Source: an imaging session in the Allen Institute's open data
# The cells that fire when the screen goes blank

A high-contrast moving pattern ought to make visual cortex much busier than an empty grey screen does. In the upper layers of this mouse's primary visual cortex the difference was modest. On average, the recorded excitatory neurons were only about 10 to 30% more active during drifting gratings than in the grey gaps between them, depending on the weight given to a few very active cells. What changed most was which neurons fired. One cell in six belonged to the gaps, and these cells fell almost silent during most gratings.

Their activity was far from idle noise. Some marked the end of a pattern, and others kept firing while their part of the screen stayed empty. Running raised their output two- to threefold, and together they tracked where the eye was pointing. All of this comes from one session in one mouse.

## The circuit and the experiment

Layer 2/3 of primary visual cortex receives visual signals largely through layer 4 and passes them on to other cortical areas. Its excitatory neurons are held in check by local inhibitory cells, and their output depends on what the animal is doing.

Here, excitatory neurons of the upper-layer Cux2 line carried the calcium indicator GCaMP6f. A two-photon microscope followed 916 of them in a four-month-old female, about 9.5 times a second. They lay at four sites, each 400 micrometres across and each imaged at roughly 140 and 240 micrometres deep. "Activity" and "firing" below mean calcium events that stood clear of the surrounding tissue. These probably reflect bursts and miss many single spikes, and cells that never fired probably went unseen. Time courses follow the calcium itself, allowing for its half-second decay.

The mouse was head-fixed, free to run and had no task. For ten minutes, small grating patches flashed back to back at 81 positions. Then came 56 minutes of large gratings: four directions 45 degrees apart, five stripe widths and five drift rates, each combination shown 15 times. Every grating lasted one second and was followed by 1.25 seconds of grey. The recording ran on for a minute after the last one.

The standard properties were present. Responses reached half their peak about 0.1 seconds after a grating appeared. Thirty percent of cells had a detectable receptive field, the region of the screen that excites a cell, and the four sites viewed regions up to nearly 60 degrees apart. Seventy-four percent of cells distinguished among the gratings. Only about 3% fired to any one presentation, yet the population identified its direction on 96% of test trials. I call the 588 selective cells outside the gap population "grating cells". Half of them preferred the slowest drift, one cycle per second.

## One cell in six belongs to the gaps

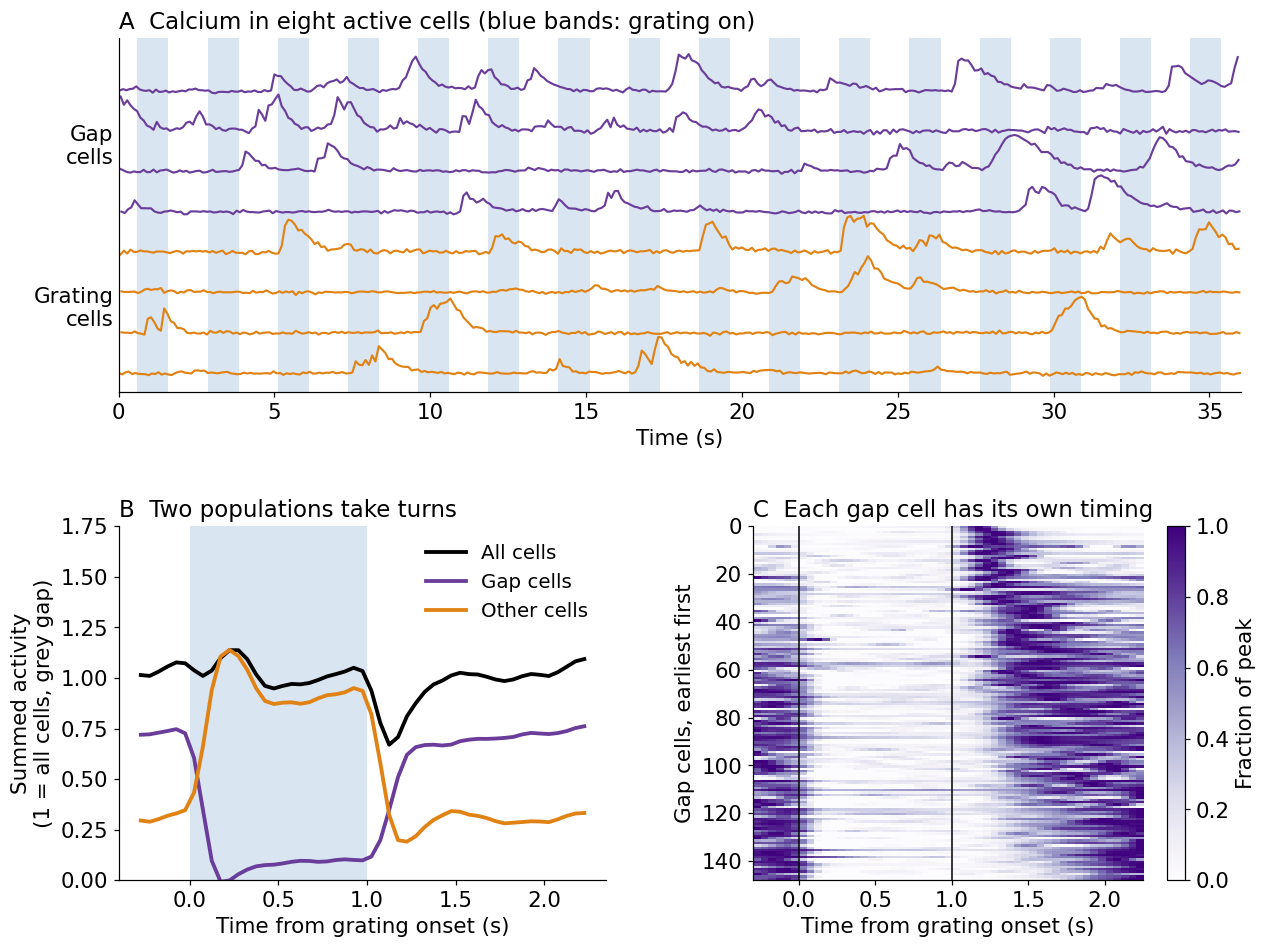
In all, 148 cells, or 16%, were reliably more active in the gaps than during gratings. These "gap cells" supplied 66% of all activity in the gaps and only 5% during gratings. A grating cut their firing by 91% within about a tenth of a second. Panel B shows the handover.

With one population replacing the other, total activity during gratings was 1.08 times that in the gaps (95% interval 0.85 to 1.36). This near-balance leans on a few cells. Ten gap cells supplied 31% of all activity in the gaps, and without the five most active cells the ratio was 1.29. It was 1.26 when every cell counted equally. It also ranged from 0.63 to 1.87 across sites, and from 1.44 for the slowest drift to 0.84 for the fastest.

Gap cells made up 10 to 21% of each site and were equally common at both depths. They were scattered among their neighbours without clustering, and the typical one was about twice as active as the typical other cell. Their rejection of gratings was broad but not absolute: about a quarter had a particular grating that drove them to more than twice their gap level.

The suppression was robust. All 101 cells identified from half the trials kept their preference in the other half. The drop was 88% in raw fluorescence rises, with no correction for surrounding tissue. It was 91% when the mouse stood still, and also 91% when the eye was steadiest.

Other work makes such cells plausible. Huang and colleagues (2026) classed 17 to 43% of excitatory cells in visual cortex as stimulus-inhibited, depending on the protocol. Millman and colleagues (2020) found that layer 2/3 cells of this same line respond more to low contrast than to high. In their study, strong gratings drove somatostatin interneurons, which inhibit excitatory cells, and suppressed VIP interneurons, which can relieve that inhibition. A grating therefore probably brings broad inhibition that only well-matched cells overcome. What this session adds is the size of the exchange: the activity lost by the silenced minority offset most of what all the other cells gained.

## Early cells mark an ending, late cells a lasting absence

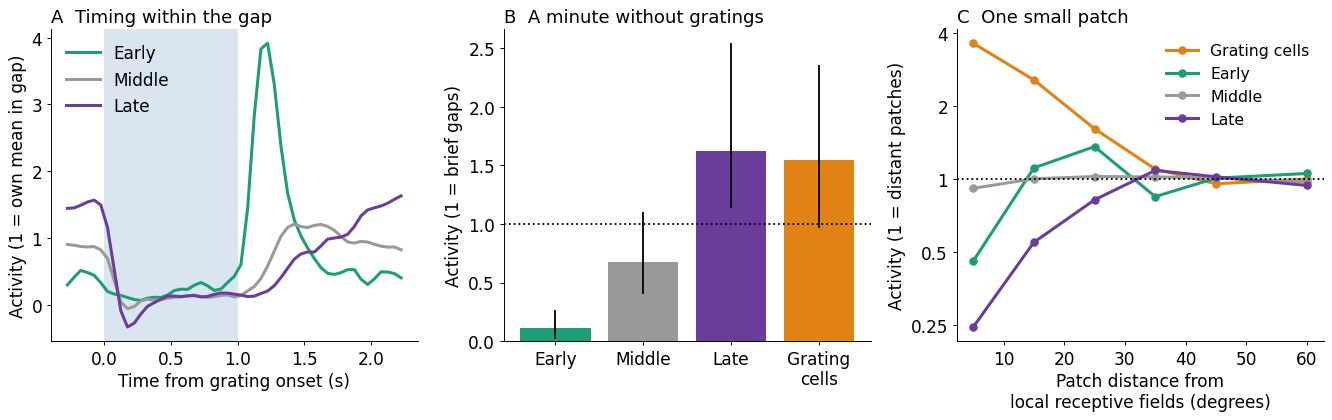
Each gap cell had its own timing, which repeated across separate halves of the trials (correlation 0.71). The timings formed a continuum, divided here into three groups. The 29 early cells peaked 0.2 seconds after a grating vanished and then faded. The 70 middle cells peaked at about 0.5 seconds. The 49 late cells needed about half a second to reach half strength and were still climbing when the next grating cut them off. (Their brief dip below zero in panel A comes from the allowance for calcium decay.)

A ramp ahead of a regular event looks like anticipation, but the final minute argues against that reading. With no more gratings coming, late cells kept firing, at 1.6 times their average in the preceding gaps during running. That is roughly the level they reached by the end of a gap. The low background firing of grating cells rose by a similar factor, whereas early cells dropped to less than a quarter of their gap level. The gap population showed no clear echo of the 2.25-second rhythm. Suppression was also at full strength over the first five gratings, though what the mouse had seen on earlier days is unknown. One observation leaves room for experience: the late cells' lag was less pronounced in the first 20 gaps than in the next 80, though that is a small sample.

Early cells also carried information about what had just ended. In 18 of the 29, the burst depended on which grating had preceded it.

The likely explanation is that early cells respond to the offset itself, through rebound from inhibition or through offset signals arriving from earlier stages. Late cells seem to have a standing drive that gratings interrupt, and their ramp is the recovery. Huang and colleagues reached a similar conclusion about ramps by varying the intervals between stimuli.

## A small patch is enough to quiet the late cells

The patches from the first ten minutes give an independent view of these cells (panel C above). A quarter-second patch within 15 degrees of a site's receptive fields tripled the activity of its grating cells, compared with distant patches. The same patch cut the late cells' summed activity to about a third, and roughly halved that of the typical late cell. Of the 30 late cells active enough to judge, 26 fired less. The suppression faded by about 30 degrees, over the same distance as the excitation of their neighbours.

Early and middle cells showed no reliable net change. In the middle group this concealed a mixture, with 37 of 53 cells firing less while others were excited. Indeed, at least 20 of the 148 gap cells, five of them late cells, were clearly excited by a patch in the right place. These may be ordinary pattern detectors that a large grating silences by also covering their surroundings.

Most of the testable late cells, however, had something like a receptive field in reverse: a pattern in one particular part of the visual field quieted them. A general startle or change in alertness could not be so specific to place. Inhibition recruited by neighbouring grating cells would produce this match. So would input from thalamic cells that are themselves suppressed by gratings, which exist in mice (Aydın and colleagues, 2018). This recording cannot separate the two.

## Running amplifies both populations

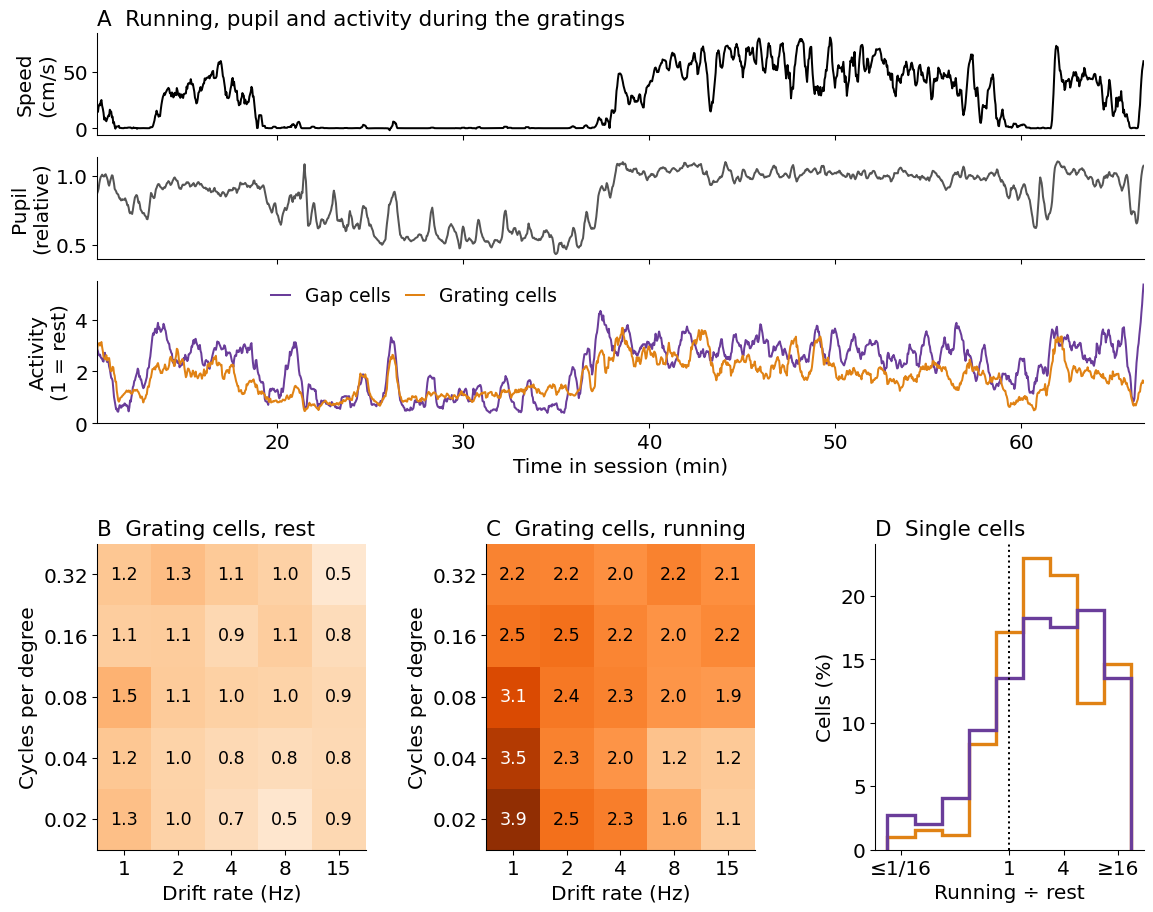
This mouse alternated between extremes. It ran during 848 of the 1,500 gratings, at a median of 45 centimetres per second, and rested during 533. One rest lasted about 18 minutes. At rest its pupil was 62% of its running width and its eyelids drooped, so it may have been drowsy.

Running multiplied the grating cells' responses by 2.2 and the gap cells' firing on grey by 2.9, or by 1.8 and 2.4 when the faintest events were also counted. It acted much like a switch. Grating cells gained 2.2-fold below 20 centimetres per second and 2.3-fold above 50, and gap cells gained 2.9-fold and 2.8-fold. Because both populations rose, the balance between pattern and blank survived the change of state.

Individual cells differed widely (panel D). Running significantly raised 43% of grating cells and 46% of gap cells. It lowered 10% of gap cells, but only 4% of grating cells, which is close to chance. A cell's reaction to running was a fairly stable trait. Between the earlier and later parts of the session it correlated at 0.69 for gap cells and about 0.6 for equally active grating cells.

Drooping lids do not explain the weak resting responses, which were no larger when the eye was more open. Nor did a wide pupil substitute for running. On the resting trials with the widest pupils, grating cells stayed at 0.9 times their resting average and gap cells reached only 1.3 times. Running and high arousal still overlapped too much to separate fully.

The boost was uneven across gratings (panels B and C, where 1 is the average resting response). Coarse, slow gratings gained 2.7-fold, fine gratings 2.1-fold and coarse, fast ones 1.7-fold. Across all drift rates, coarse and fine gratings gained about equally, whereas earlier imaging found that running favours fine detail (Mineault and colleagues, 2016). The advantage of coarse, slow gratings is tentative. It appeared at only two of the four sites, and it vanished from the summed activity when running was compared with wide-pupil rest. Fine gratings did become easier to tell apart during running, with direction read correctly on 95% of trials against 81% at rest.

The gratings in turn paced the mouse. Its speed swung by about 10 centimetres per second with each cycle, slowest early in the grating and fastest in the gap. This cannot be what creates gap cells, which alternated just as sharply at rest.

The gain probably comes from neuromodulators and thalamic input acting on the local inhibitory circuit. Pakan and colleagues (2016) found that excitatory cells are largely unmoved by running in darkness. The strong effect here may mean that a lit, empty screen is itself an input that running can amplify.

## Gap cells track the position of the eye

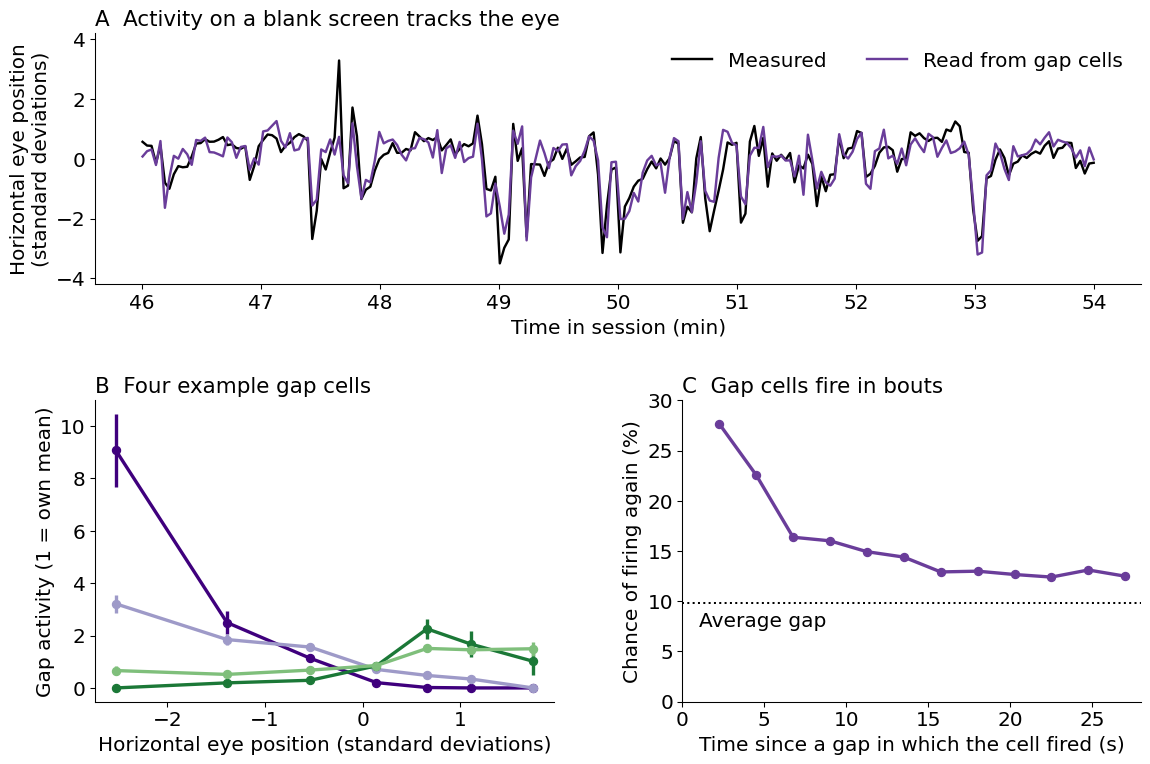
While the mouse ran, its eye made sudden horizontal jumps and drifted back over several seconds. Among the 78 gap cells that fired often enough to test, at least 28 depended on eye position beyond any effect of speed, pupil or eyelid. Twenty preferred one side and eight the other. By the same standard, only 21 of 166 grating cells depended on eye position during gratings.

Most individual effects were small. Eye position explained a median of 4.5% of the variation in these 28 cells, and 33% in the strongest. Together, however, the gap cells followed the eye closely. Their activity predicted its position in withheld stretches of time with a correlation of 0.77, against at most 0.11 when the two records were shifted out of step.

The correlation remained 0.70 on trials without a rapid eye movement, so the signal concerns where the eye rests. It was 0.63 after allowing for speed, pupil, eyelid and slow drift. It was 0.69 without the most off-centre site, whose cells were the likeliest to see the screen's edge. Gap cells had no monopoly on the signal: equally sized sets of grating cells reached 0.43 during gratings, and all of them together reached 0.67.

Two mechanisms are plausible. Eye jumps in head-fixed mice accompany attempted head turns (Meyer and colleagues, 2020), so these cells may receive a signal about gaze or posture. Alternatively, a grey screen may not be blank to them. Shading, edges or the mouse's own whiskers could slide across their receptive fields as the eye moves. My guess is that some gap cells are sensitive detectors of faint, stationary features that strong gratings swamp. A recording in darkness would test this.

## Cells fire in bouts, but rarely as a group

The sharp alternation might suggest that gap cells form one tightly coupled assembly. They did not. During running, only about 10% of them fired in any one gap, although nearly every gap recruited at least one. Their trial-to-trial fluctuations correlated at just 0.012 within a site and 0.006 between sites, or about twice that in the calcium signal itself. The strongest shared pattern accounted for 3.6% of their variation, against 1.4% by chance.

Single cells nevertheless persisted (panel C above). A typical active gap cell fired in 10% of gaps, but in 28% of those that followed a gap in which it had fired. Most of this excess faded within 15 seconds. A bout thus outlasted the gratings that interrupted it, and eye position explained little of it. Slow changes in a cell's excitability or input are a likely cause, although lingering calcium could exaggerate the shortest intervals.

Grating cells were similarly independent, with a mean correlation of 0.006 within a site. What they did share followed their preferences. Pairs with closely similar tuning correlated at 0.040, and dissimilar pairs at 0.001. Similar pairs at different sites still reached 0.031, although they viewed different parts of the screen and could not contaminate each other's signals. About half of this came from swings in the responsiveness of the whole population, which move two cells together whenever they answer the same gratings. The rest may reflect widespread input to cells with like preferences, or a shared effect of eye movements on the image.

## Responses hold up through the second and the hour

Grating cells peaked about 0.2 seconds into a grating, eased by about a fifth, and then held that level until it ended. No fatigue visibly carried across the gap. A grating that followed a similar one, with the same direction and a similar stripe width, drew a 17% larger response than one that followed a dissimilar grating (95% interval 10 to 25%).

This enhancement was largely gone one presentation later. It was also absent in cells that had stayed silent on the previous trial. It may reflect a brief rise in excitability after firing, or simply an indicator that responds more strongly when some calcium remains. Either way, there was no sign of net suppression by repetition.

Over the hour, responses during running ended within 3% of where they began. They were about 30% higher just after the long rest and subsided over the next quarter of an hour, which may reflect renewed alertness or recovery during rest. The code itself held steady. The activity patterns that identified direction on 92% of early trials still did so on 90% some 46 minutes later. In both the first and last stretches of running, 93% of gap cells preferred the gap. With a hundred gratings interleaved, probably no one of them recurred often enough to wear its cells down.

## What this says about the circuit

In this mouse, a pattern changed the membership of the active population far more than its total output, while running changed the total. An area listening to these cells could learn which grating was present, that one had just ended, or that a particular region was still empty. The grey screen, usually treated as the baseline for measuring vision, was an active state with its own cells. Whether those cells are a distinct type, or ordinary neurons whose preferred stimulus is small, faint or still, remains open.

